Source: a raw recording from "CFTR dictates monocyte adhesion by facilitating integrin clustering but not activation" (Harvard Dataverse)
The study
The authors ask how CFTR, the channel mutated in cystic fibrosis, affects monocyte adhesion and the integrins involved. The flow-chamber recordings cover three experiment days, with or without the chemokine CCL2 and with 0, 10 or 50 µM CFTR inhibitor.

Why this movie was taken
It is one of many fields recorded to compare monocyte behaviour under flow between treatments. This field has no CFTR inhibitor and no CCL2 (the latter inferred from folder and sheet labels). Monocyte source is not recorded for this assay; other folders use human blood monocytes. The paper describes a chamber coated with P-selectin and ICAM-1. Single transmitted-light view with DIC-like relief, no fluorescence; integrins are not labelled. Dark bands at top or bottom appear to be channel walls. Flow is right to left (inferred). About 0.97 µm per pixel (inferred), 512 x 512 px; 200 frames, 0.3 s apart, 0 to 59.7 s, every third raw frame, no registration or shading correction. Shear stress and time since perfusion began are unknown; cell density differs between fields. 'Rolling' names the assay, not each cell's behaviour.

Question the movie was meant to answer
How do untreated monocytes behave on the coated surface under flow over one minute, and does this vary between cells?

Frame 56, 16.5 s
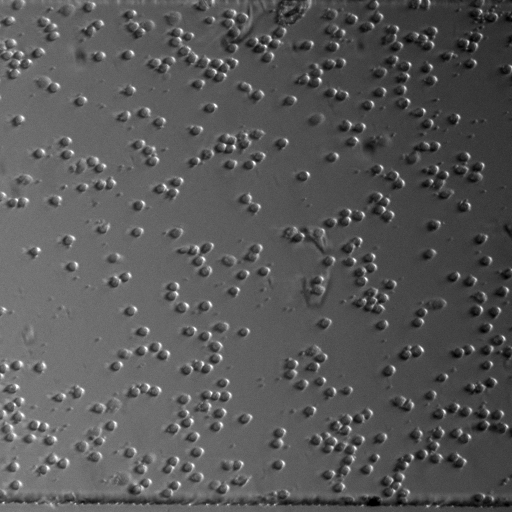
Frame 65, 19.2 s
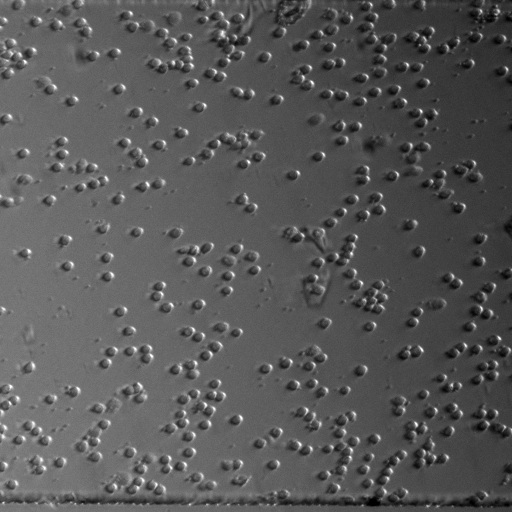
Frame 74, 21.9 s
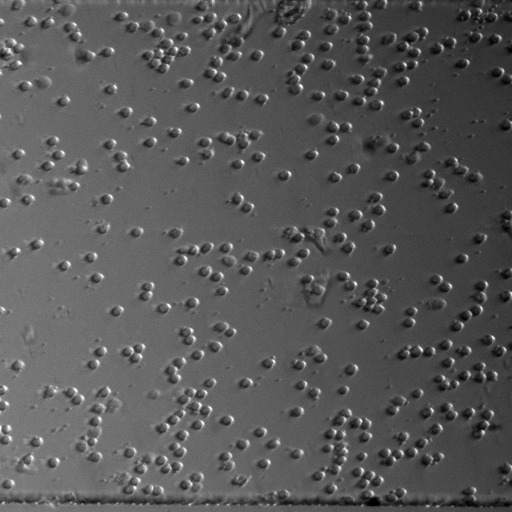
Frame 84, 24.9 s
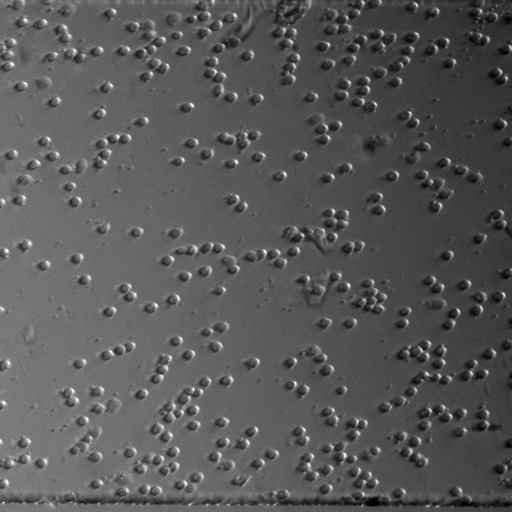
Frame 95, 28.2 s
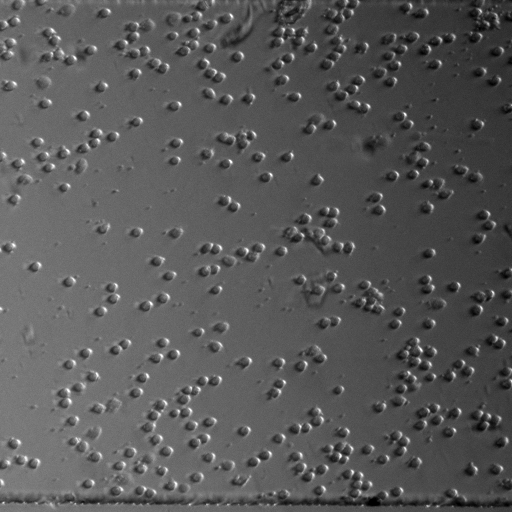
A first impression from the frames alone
One monocyte creeps almost uniformly at about 0.7 µm/s for some 40 s, neither normal roller nor arrested cell. Seen: the cell keeps its level across the flow and advances a little in nearly every sheet frame, about 29 µm in 41 s by eye. Neighbours roll at 2–5 µm/s and held cells do not move. The notes treat behaviour as roll, slip or hold, but this steady slow state suggests a third class. Established: on selectin plus ICAM-1, neutrophils show integrin-dependent slow rolling when selectin signalling extends LFA-1 without full activation. Inference: some monocytes may be in that intermediate state without CCL2. Dense PSGL-1 bonds, small cell size (less drag) or long membrane tethers could also explain it.

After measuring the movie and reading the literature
One small cell rolls slowly for a minute
One unusually small cell rolled steadily at about a quarter of its neighbours' speed for the whole minute, but other steady slow cells occur in all six recordings measured (35 of 1,463 moving tracks), and nothing in them shows a separate class or that integrins slow these cells.

No test of mechanism was possible: there is no integrin blockade, no coating without ICAM-1 and no cell identity. The behaviour itself is real. One small round cell (1 of 414 tracks) moves 28.7 um downstream between frames 56 and 194, at 0.68 um/s, and keeps this pace for the whole minute, 0.62-0.74 um/s in each quarter, on a still stage. Neighbours roll at a median of 2.6 um/s. Sampling every third raw frame could hide brief stops but could not create the track.

Its slowness belongs to the cell. Two of two cells tracked along its path are faster on the same pixels, 3.4 and 2.8 um/s, so a sticky patch or slow local flow is unlikely. Small size alone is not the reason: similar small cells roll at 1.3-3 um/s.

It is smooth, but not uniquely. Per 4 um step its variation is 0.19 against 0.47 for rollers, with only 2 of 1,444 tracks lower. That rests on nine independent steps. Over equal 36 um segments 22 others of 1,641 are as smooth, 9 in this field, and per unit time its variation of 0.30 matches rollers at 0.33. At one contact it steps back 2 um.

Nor is it alone. Counting tracks of 15 s or more at 0.4-0.95 um/s with few pauses gives 8 of 320 movers here and 35 of 1,463 over six movies, present in 6 of 6 but lasting 27 s or more in only 13. Whether they form a class is unresolved. This field needs no slow component, but up to 20 injected cells went unseen. Two components are preferred in 3 of 6 fields; the CCL2 field has one at 0.66 um/s, where only 14 of 66 slow tracks are unpaused. That counts against a simple continuum, and does not show a steady state.

Integrin-assisted slow rolling remains possible. The nearest paper opened, PMC4411303, reports 0.36 um/s on E-selectin plus ICAM-1 but 0.50 on E-selectin alone, so speed does not identify integrin use. An evenly decorated cell is an equally good reading, since PSGL-1 beads roll evenly (PMC5349612). Crawling at 41 um/min is near arterial patrolling, but the cell stays round and straight. Texture turnover suits rolling but overlaps held cells.

The source paper could not be opened. I take this as one cell at the slow, smooth end of known rolling. Deciding otherwise needs the raw frames, many more fields, and beta2 blockade or P-selectin alone.

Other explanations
1. Integrin-assisted slow rolling (PSGL-1 signalling, extended LFA-1 on ICAM-1), about 15%, untested: ICAM-1 is reported in the coating. Speed does not identify it: E-selectin alone gives 0.50 um/s in PMC4411303.
2. A different cell, e.g. a residual lymphocyte or a stiff or dying cell, about 12%, untested: 5th smallest of 414. Against: other small cells roll at 1.3-3 um/s, and footprint correlates only -0.24 with speed. Most other steady slow tracks are of ordinary or large footprint. Size as simple drag reduction fails for the same reason.
3. Active downstream crawling, about 5%: 0.68 um/s is 41 um/min, near 36 um/min for patrolling monocytes in mouse carotid, and it passes the review's rule of 2 SD below mean rolling speed (PMC5742122). Against: it stays round, runs straight and its texture changes.
4. Sticky patch, slow local flow, collision or trailing cell, about 2%: 2 of 2 followers faster on the same pixels; contacts change speed little. Some other slow tracks lie by the wall or debris (y 494, 493, 25), where this may apply.
5. Track swap or drift, about 1%: one object in kymograph, strip and frames.
Membrane tethers cannot be resolved; compatible with the main explanation.

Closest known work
Nearest, PMC4411303 (opened): mouse leukocytes in flow chambers roll at 0.50 um/s on E-selectin and 0.36 on E-selectin plus ICAM-1, slow rolling by intermediate beta2 activation. Same: sub-um/s rolling. Differs: population means, E-selectin, mouse whole blood, blocking controls. What is left as new: only that single cells on P-selectin plus ICAM-1 can hold such a pace smoothly for up to a minute beside faster rollers; no mechanism.
PMC5349612 (passages opened): single HL-60 cells on P-selectin vary in speed because adhesion is unevenly placed on the cell, while PSGL-1 beads roll extremely uniformly; offers an even-receptor reading. Differs: cell line and beads, rotation tracked.
PMC9692129 (passages opened): neutrophils on P-selectin activate beta2 integrins locally within sub-seconds; ICAM-1 slows rolling. Differs: neutrophils, labelled integrins.
PMC5742122 (passages opened): patrolling monocytes, about 9-36 um/min. Differs: in vivo crawling.
PMC3656870 (not opened; abstract): tethers and monocyte arrest on VCAM-1.

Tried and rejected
Mixture model with injected slow cells: no slow mode in this field, insensitive at 20 cells or fewer; two components preferred in 3 of 6 fields. Size as the cause: rejected. Surface patch: rejected for this cell. Texture turnover to separate rolling from sliding: inconclusive; a first version crashed. Per-time CV: ordinary. The idea that the target is nearly unique: withdrawn after loosening the length limit from 30 to 15 s. The idea that most cells in its speed range pause: wrong, 9 of 18 do not.
Limits of the data: every third raw frame hides stops shorter than 0.3 s, but cannot create a 39 um track; fast rollers (>3.5 px per frame) are fragmented, weighting counts toward slow cells; the cell was picked by eye for being steady, so its rank is selected; the 60 s excerpt hides what came before and after; it is a single-plane view, with no projection or averaging.

